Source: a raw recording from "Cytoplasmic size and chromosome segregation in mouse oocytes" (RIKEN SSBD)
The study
The authors artificially halve or double the cytoplasm of mouse oocytes, film controls alongside, and examine the spindle, which has no centrosomes, and the chromosomes during meiosis I.

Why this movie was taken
It is one of many recordings in a collection made to compare oocytes of different cytoplasmic size. The file name points to Figure 1C, but whether this oocyte is halved, doubled or control was not recorded. Left panel: confocal fluorescence, a maximum projection of 11 planes 4 µm apart, so depth is lost. The archive names no markers; green (EGFP channel) is probably spindle microtubules and magenta (mCherry channel) probably chromosomes, both inferred. Right panel: transmitted light, middle plane only. Field 53 µm, 0.119 µm per pixel; 200 frames about 5.03 min apart, 0 to 1000 min. The stage at the first frame is not recorded. Whole-field jumps are probably microscope re-centring. Images are smoothed, gamma 0.8, with fixed contrast per channel; a weak channel may show mostly background. Bleaching is uncorrected. 21 frames are missing and black. Nobody chose this recording for what it shows; it may be uneventful.

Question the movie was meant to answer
How do the spindle and chromosomes behave over time during meiosis I, and does this depend on cytoplasmic size?

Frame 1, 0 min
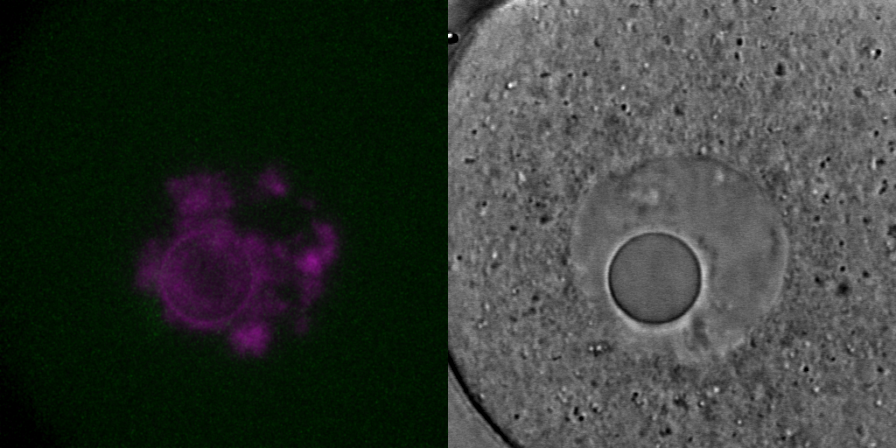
This is a fully grown mouse oocyte with its nucleus, the germinal vesicle, still intact, so it is either arrested in prophase of meiosis I or only just leaving that arrest. The smooth nucleus, about 25 µm across, excludes the granular cytoplasm and holds one large, off-centre nucleolus about 11 µm wide. The probable chromosome marker rings this nucleolus and forms clumps elsewhere in the nucleus. That resembles the "surrounded nucleolus" arrangement, which in other work marks transcriptionally quiet oocytes competent to mature, and the separate clumps are probably bivalents or heterochromatin beginning to condense.

The probable microtubule marker is dim and diffuse through the cytoplasm with no spindle, as expected while the envelope keeps most tubulin away from the chromosomes.

Normally, rising CDK1 activity dissolves the envelope. Acentriolar microtubule-organizing centres and chromatin-driven nucleation then build a microtubule ball that becomes bipolar over hours. The bivalents align, the spindle moves toward the cortex, and anaphase sends half of the chromosomes into a small polar body, once the spindle checkpoint is satisfied.

The experiment asks whether cytoplasmic volume alters this, perhaps by changing the supply of spindle components or diluting nuclear factors and checkpoint signals. The oocyte extends beyond the field, so its size class cannot be judged here.

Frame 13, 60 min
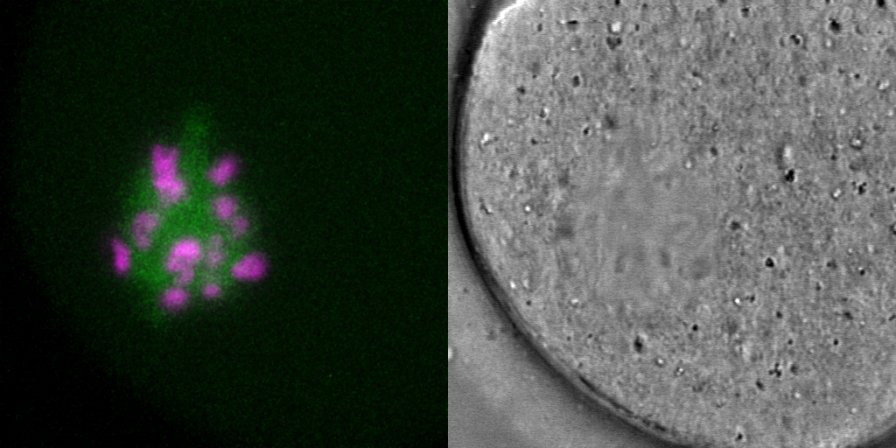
The oocyte has resumed meiosis I and is building its spindle around the chromosomes. The germinal vesicle was still intact at 15 min, although its nucleolus had shrunk from about 11 to 9 µm, and both were gone by 20 min; rising CDK1 activity probably drove this breakdown. The chromatin then drew in from about 24 to 15 µm across by 30 min while condensing, and by 40 min it had resolved into compact bodies, probably bivalents. About a dozen are distinguishable of the 20 expected, since projection overlaps them.

Microtubules appeared first as about three faint, separate patches at the margin of the chromatin, at 20 to 30 min, and by 35 min as one cloud spread through it that has strengthened since. Separate starting points are what microtubule-organizing centres would give, now that tubulin can reach the chromosomes, with chromatin-driven nucleation probably adding to the later cloud. The pattern supports the inferred marker. As this mass grew, the bivalents spread apart again, many toward its margin, probably carried outward by growing microtubules or motors. The mass tapers toward one side, but has no clear bipolar axis or metaphase plate: this is early prometaphase.

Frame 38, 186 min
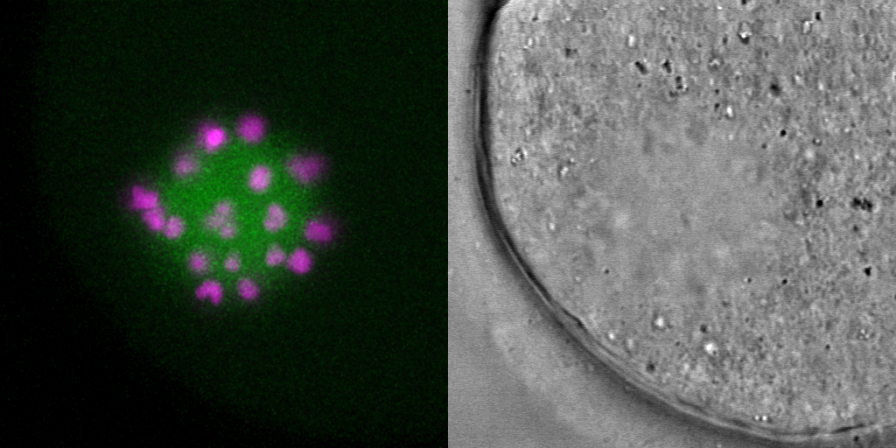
The oocyte has enlarged and rounded its acentriolar spindle into a microtubule ball, with most bivalents probably on its surface. The taper seen at 60 min was lost by about 101 min, so it was no lasting pole. Microtubules filled the centre while many bivalents ringed it. The mass rounded from about 20 by 15 µm at 60 min to a ball 18–19 µm across, and its total signal rose by nearly half while its brightness rose only about a tenth, so it gained volume more than density. The bivalents' spread grew from about 18 to 24 µm across by about 126 min, supporting the idea that growing microtubules or chromosome-arm motors push them outward. Bivalents that look internal may lie on the ball's upper or lower face. In other work, such outward transport precedes a ring-like prometaphase belt; an end-on belt could look similar, but depth is lost here.

Since about 146 min the bivalents have mainly shifted places. About 17 bodies are now distinguishable, so fewer overlap. Nearly three hours after envelope breakdown, there is no clear bipolar axis, metaphase plate or approach to the cortex. Granules stay out of the spindle region, probably physically excluded.

Roughly a third of the oocyte's outline is in view, and its curvature suggests a diameter near 75–80 µm. Intact mouse oocytes measure 70–80 µm (PMC4728387), whereas halving or doubling the volume should give about 60 or 97 µm, so this is probably normal-sized, if the hidden part is equally round.

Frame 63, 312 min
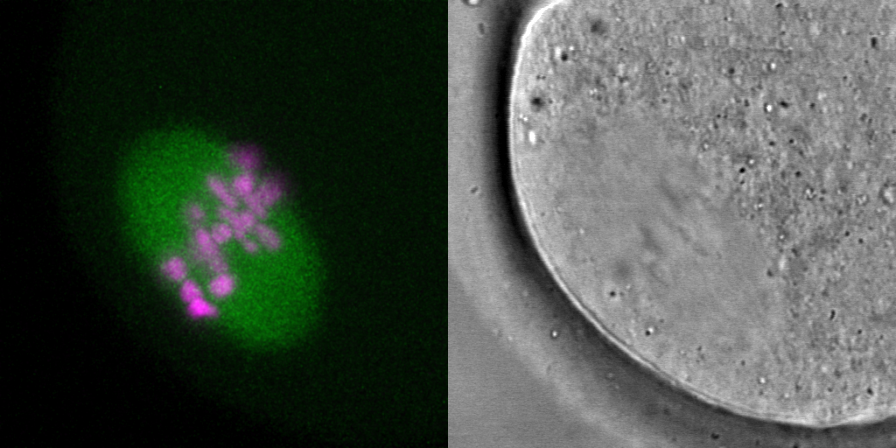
The oocyte has turned its microtubule ball into a bipolar spindle and is bringing its bivalents to the equator. Through 226 min the ball stayed roughly round, about 20 by 17 µm, with bivalents shuffling over it. Symmetry then broke quickly: the mass was about 24 µm long by 236 min and 27 µm by 246 min at an unchanged width, nearly four hours after envelope breakdown. That falls within the 3.4 ± 1.3 h reported for stable bipolarity in control oocytes (PMC7253481). By 251 min the bivalents formed a hollow, tilted ring with microtubules extending beyond it, supporting a surface position and resembling a prometaphase belt. By 277 to 291 min the spindle was a barrel with broad, unfocused ends, about 30 µm long and little changed since. Motors such as kinesin-5 probably sorted microtubules into opposing arrays and slid them apart. Local brightness fell as total microtubule signal rose by about a third, so growth as well as rearrangement took part.

The ring now appears as a ragged equatorial band, through congression, an edge-on view or both. Several bivalents lie stretched along the spindle axis, suggesting that homologous kinetochores are being pulled toward opposite poles. Alignment is incomplete, making this late prometaphase, nearly five hours after envelope breakdown.

The barrel's nearest edge is about 6 µm from the cortex in projection, against about 8 µm at 226 min, largely because the spindle lengthened; sustained migration is not yet clear.

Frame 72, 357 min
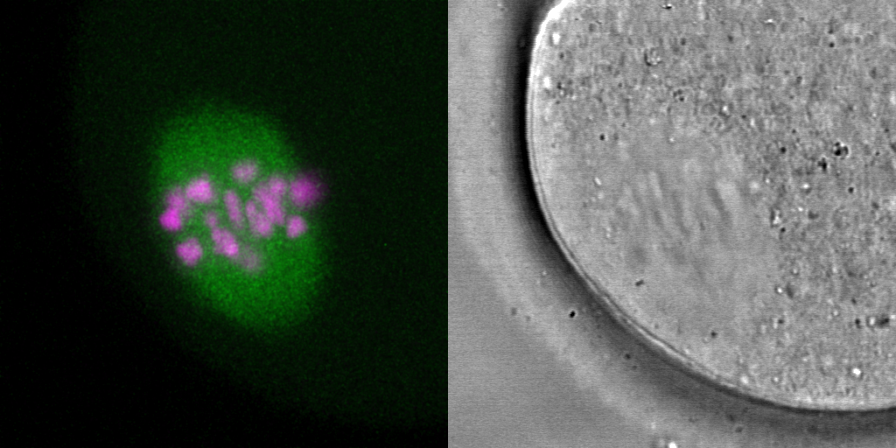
The oocyte holds its bipolar spindle in late prometaphase or early metaphase, with bivalents under tension but no anaphase. Many lie as short rods parallel to the spindle axis, also visible in transmitted light, as expected when homologous kinetochores are pulled toward opposite poles while chiasmata hold them together.

The bivalents have not settled into a steadily tighter plate. They formed an open ring at 322 to 327 min, a compact band at 342 min, then a broader oval with an emptier centre by 352 to 357 min. Tilting of a persistent belt probably explains much of this, though individual bivalents may also oscillate.

The barrel has shortened in projection from about 28 to 26 µm and swung roughly 20°. Tilt in depth could produce the shortening, although a real change in spindle length is possible. The nearest edge stays about 6 µm from the cortex, with the nearer pole's end about 9 µm away. That is reorientation, perhaps driven by cytoplasmic actin, with no net cortical approach. Checkpoint signalling or low APC/C activity probably still restrains separation.

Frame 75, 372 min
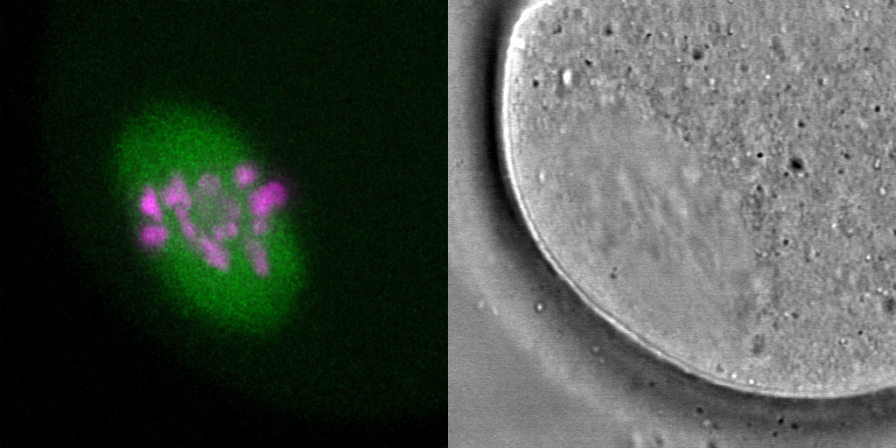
The oocyte still holds its bivalents on a bipolar spindle without anaphase, and they remain arranged as a belt. They looked like a compact band at 362 to 367 min, then like an oval with an almost empty centre at 372 min, with microtubule signal visible through the gap. The opening took only about 5 min, and the spindle kept its projected length of 26–27 µm. This favours a modest tilt of a belt about 18 µm wide, though bivalents shifting within it may contribute. The band is therefore not evidence of tighter alignment.

Several bivalents remain elongated along the axis, suggesting sustained tension on paired homologues, and none has visibly separated. The spindle axis has swung back by roughly 10–15°, against the turn seen by 357 min, so this is rocking rather than steady rotation. Its nearest edge stays about 5–6 µm from the cortex, so there is no approach. Cytoplasmic actin probably drives the rocking, but is not seen here.

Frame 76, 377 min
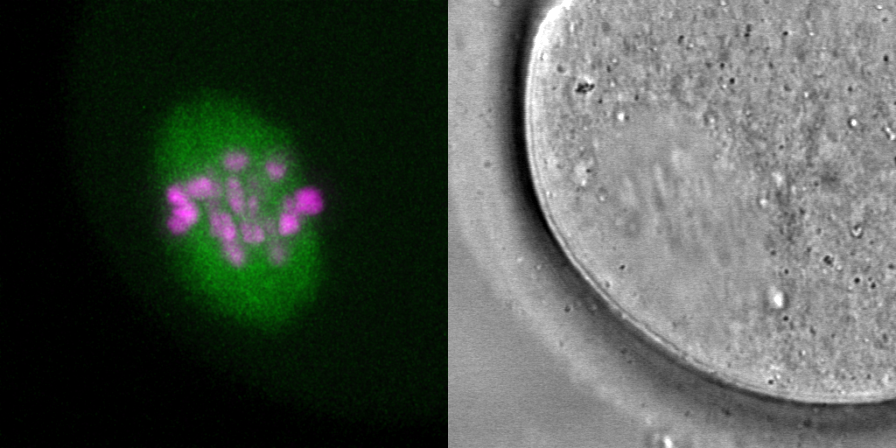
The oocyte still holds its paired homologues on a bipolar spindle without anaphase, and the spindle keeps rocking in place. Its axis has turned by roughly 10° in 5 min, back toward its heading at 357 min, while its length stays near 27 µm. Measured against the cell edge, which itself shifted in the field, its nearest edge is still between 5 and 6 µm from the cortex. This looks like back-and-forth movement within a dynamic, probably actin-rich cytoplasm rather than directed migration.

Elongated bivalents lying along the spindle axis now occupy the gap that was open 5 min ago. The belt remains about 18 µm wide, with bright clusters at both flanks, so rotation bringing its near and far faces into a different overlap probably explains most of this. Individual bivalents may also have oscillated along the axis. Their stretched shapes still suggest tension without visible homologue separation.

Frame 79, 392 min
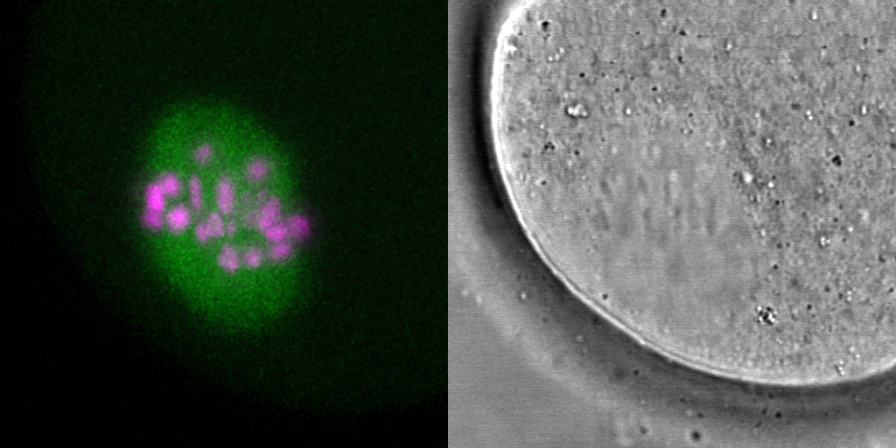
The oocyte still holds its homologues together on a bipolar spindle, which continues to rock without nearing the cortex. The axis swung about 15° one way by 387 min, then about 20° back at 392 min, while the projected length stayed near 26 µm. Against the cell outline, which itself moved in the field, the spindle's nearest edge remains about 6 µm from the cortex and the nearer pole's end about 7–8 µm, within a micrometre of its place at 377 min. The opposite pole has moved several micrometres inward, away from the adjacent cell edge, as rotation would carry it. Cytoplasmic actin flow or pulling could drive these swings, but their reversals and the unchanged gap argue against sustained migration.

The bivalent belt went from a denser band at 382 min to a looser oval, again consistent with changing tilt plus individual oscillation. Rods parallel to the axis persist in both fluorescence and transmitted light, so tension probably remains, with APC/C not yet active enough to trigger homologue separation.

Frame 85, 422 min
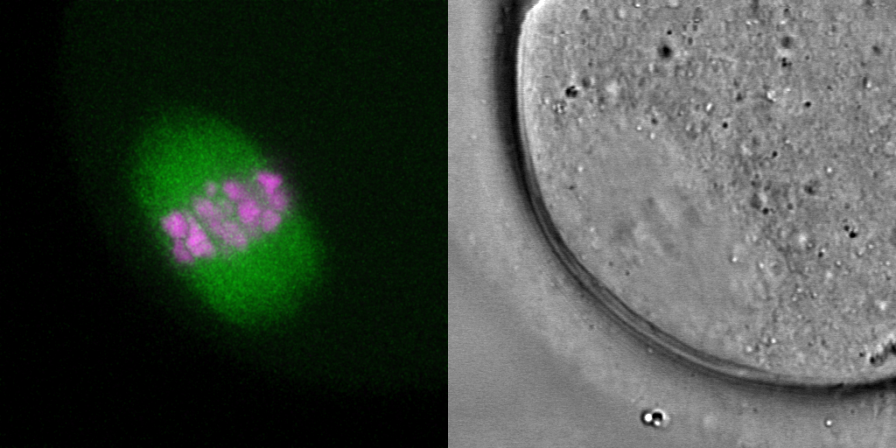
The oocyte is gathering its bivalents into a tighter equatorial plate, while homologues remain paired. Through 402 min the bivalents formed a loose oval; between 407 and 412 min this flattened into a band, and by 422 min it was about 8 µm thick along the spindle axis, against roughly 13–15 µm at 392 min. Edge-on viewing explains part of that, but the belt also narrowed from about 19 to 15 µm while the spindle slimmed from 18 to 16 µm at a similar projected length of about 25 µm. Simple tilt would not readily narrow both, so some real congression is likely, making this probable metaphase. With the plate now nearly edge-on, that length is also short of the 30 µm barrel at 291 min, so the spindle has probably truly shortened since then.

The spindle swung back by about 20° after 402 min. Its deeper pole moved several micrometres toward the adjacent cortex, the other pole made no further approach, and its flank closed from about 6 to 4 µm. The spindle is thus settling roughly parallel to the cortex, probably through actin-driven forces. No anaphase is visible.

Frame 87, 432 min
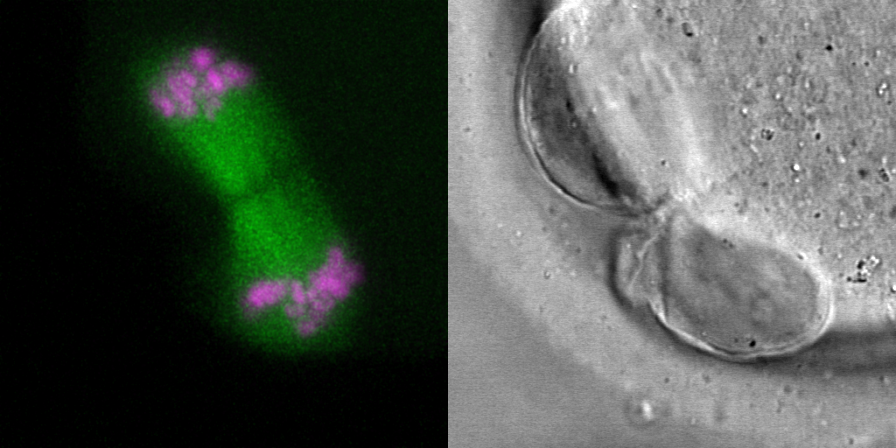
The oocyte has entered anaphase I and started cytokinesis, almost seven hours after envelope breakdown. Its homologues separated within 5 min: two chromosome sets lay about 16 µm apart at 427 min and about 27 µm apart by 432 min, with no laggard visible in projection. Separase has probably cut the arm cohesin holding chiasmata together, so APC/C was probably already active before 422 min, when no separation could yet be seen.

At 427 min spindle microtubules still extended beyond both sets, which have since neared the poles, while the spindle lengthened and its midzone brightened. Poleward shortening and antiparallel sliding probably both contribute.

The cortex beside the spindle first flattened, then bulged near both chromosome sets, with a deep furrow pinching the midzone between them. Chromatin Ran-GTP and central-spindle RhoA probably drive this actomyosin response. One set lies within the more distal bulge, but with the spindle nearly parallel to the cortex, the final division and its asymmetry are undecided.

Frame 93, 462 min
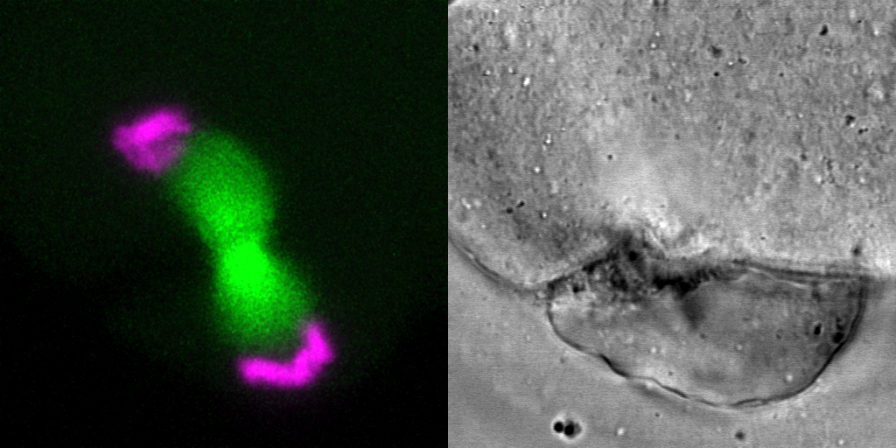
The oocyte has nearly completed an asymmetric cytokinesis, settling what was undecided at 432 min: one chromosome set lies in the polar body and the other in the oocyte. Until 457 min both cortical bulges grew, with the furrow cutting in mainly from the cortical side while the spindle arched around it. By 462 min the bulge on the oocyte side had merged into granular cytoplasm, and the egg surface had swung relative to the spindle, which now crosses the boundary steeply instead of lying along it. In activated meiosis II eggs, where the spindle also starts parallel to the cortex, a one-sided midzone furrow likewise precedes rotation (PMC3179692), and two protrusions form of which one becomes the polar body (PMC6168559).

The midzone waist brightened sharply in those 5 min while narrowing only slightly, to about 6 µm, probably as the actomyosin ring bundled its microtubules into a forming midbody. Abscission is not visible.

The thin gap in microtubule signal across the midzone until 457 min, matched by a line in transmitted light, probably marks dense antiparallel overlaps excluding the label.

Set separation peaked near 35 µm at 447 min, then fell to about 32 µm as the spindle bent. Microtubules have withdrawn from the outer poles, and by 447 min the separate chromosomes had packed into compact masses, a telophase-like state.

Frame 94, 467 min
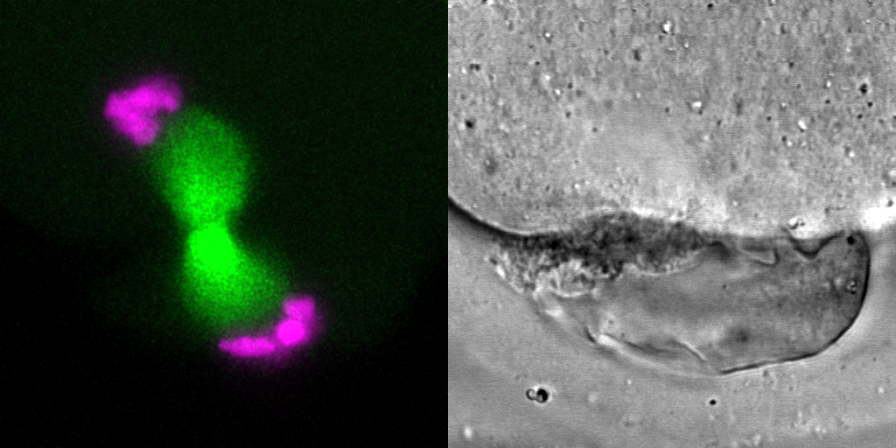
The oocyte is closing its cytokinetic ring further around the spindle midzone, sharpening the boundary between egg and polar body. The microtubule waist has narrowed from about 6 to 5.5 µm and lies along the granular interface between the two cells. Most of the brightest midzone signal sits just on the polar-body side. The actomyosin ring is probably compressing antiparallel microtubules into a midbody precursor, but microtubule signal still crosses the waist, so abscission is not visible.

Chromosome separation holds near 31 µm, so spindle elongation has ended and constriction now dominates. The oocyte's set remains a compact cluster beyond the spindle end. The polar-body set has changed from a continuous curved band to a bright round clump with flanking pieces, probably through rotation or local clumping.

In the middle plane the polar body spans more width, and part of its surface has become ragged, granular and folded. Cortical blebbing or membrane remodelling could produce this, but so could a changed optical section; loss of integrity is not established.

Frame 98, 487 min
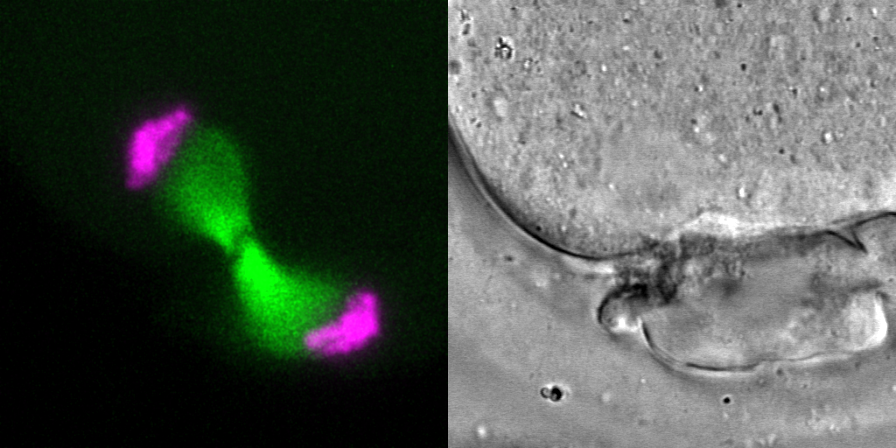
The oocyte is converting its spindle midzone into a midbody as the cytokinetic ring closes. The microtubule waist has narrowed steadily, from about 5.5 µm at 467 min to 4.3 µm at 472 min and 2.4 µm now, as a ring contracting at a nearly constant rate would do. From 472 min a thin, label-poor line crosses it, separating two bright flanks. This resembles the gap seen until 457 min and probably marks dense antiparallel overlaps, packed with proteins such as PRC1, that exclude the microtubule label. Microtubule signal on both sides still meets at the waist, so abscission is not visible.

Chromosome separation stays near 31–32 µm while the division axis turns about 15°, so the spindle is swinging rather than elongating. The fragmented polar-body set was continuous again by 472 min, making rotation or transient clumping the likelier explanation at 467 min. Both sets have become compact bars at the spindle ends.

The polar body's ragged zone has shrunk to a patch beside the waist, with a rounded bleb next to it. This suggests cortical remodelling, and its outline gives no sign of rupture.

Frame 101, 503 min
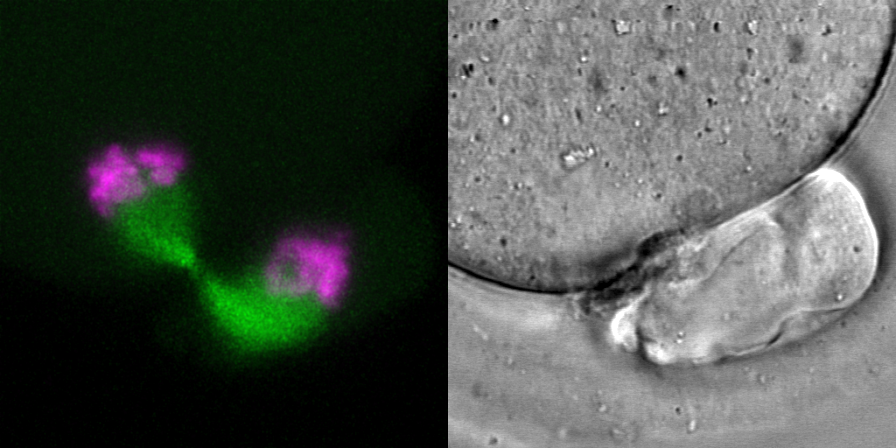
The oocyte is thinning the last microtubule bridge to its polar body, and the divided spindle now folds at that bridge as though hinged. The waist has narrowed from about 2.5 to 1.5 µm and its bright flanks have dimmed, probably because midzone microtubules are being lost as the ring closes on the midbody. The label-poor line has blurred since 497 min, but faint signal still crosses, so abscission remains unproven.

The nearly straight halves now meet at roughly 120°, with the polar-body half swinging along the egg surface. Projected chromosome separation fell from about 32 to 25 µm, mostly through this bend, plus probable tilt in depth. Both compact bars opened into broader, dimmer shapes, the polar-body set into a ring; tilt or the first dispersal of the chromosomes would explain this. Decondensation could look similar, but in other work mouse oocytes normally proceed to meiosis II with condensed chromosomes.

The polar body's outline has smoothed against the egg, while folds and granular material persist by the waist, supporting cortical remodelling without evident rupture.

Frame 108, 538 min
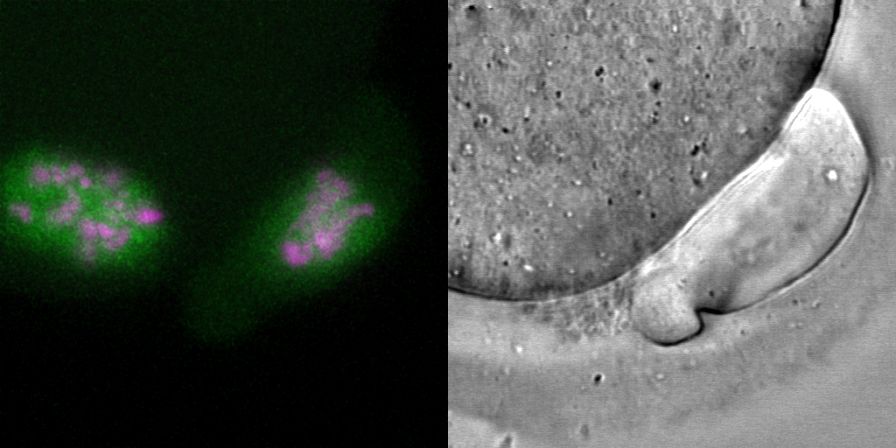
The egg has gone straight from anaphase I into building a meiosis II spindle, while the last microtubule bridge to the polar body has disappeared. The bridge faded abruptly to a trace by 508 min and left a clear gap by 523 min. Midzone microtubules have therefore been lost, although a membrane link too fine to see may remain.

By 508 to 513 min the egg's chromosomes were loosening, and by 523 min they were discrete bodies, probably dyads, scattered over a new elongated microtubule mass about 22 µm long. They spread from about 11 to 21 µm, with no plate or clear poles since, resembling prometaphase I. Their condensation argues against the decondensation considered at 503 min. Cyclin B resynthesis and Mos–MAPK activity probably prevent interphase.

The polar body's chromosomes stay clustered, with weaker, diffuse microtubule signal concentrated around them, suggesting less effective spindle assembly. Its folds have smoothed, and a rounded lobe is set off by a notch near the former waist, probably by cortical contraction.

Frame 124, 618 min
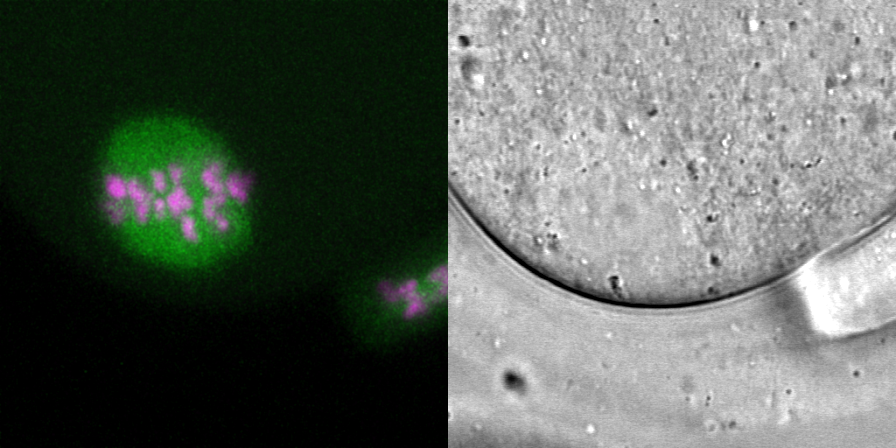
The egg has reshaped its meiosis II microtubule mass from an elongated form into a ball, then probably a broad bipolar spindle, repeating the order seen in meiosis I. Its presumed dyads were still spread over a ball roughly 15 µm across at 603 min. By 618 min they formed an uneven equatorial band about 9 µm thick, with microtubules on both sides over about 18 µm. Congression, rotation to an edge-on view or both could bring about so rapid a change. The band runs roughly parallel to the nearby cortex, so the inferred axis points toward it.

The polar body's chromosomes were drawn into a chain along its length, spreading from about 12 to 33 µm by 593 min, with microtubule signal alongside. Microtubule-driven elongation, cell flattening or both could stretch them; ordered segregation is not evident. The lobe set off by a notch at 538 min merged back by about 578 min. A later indentation farther along suggests continuing cortical contraction, not completed division.

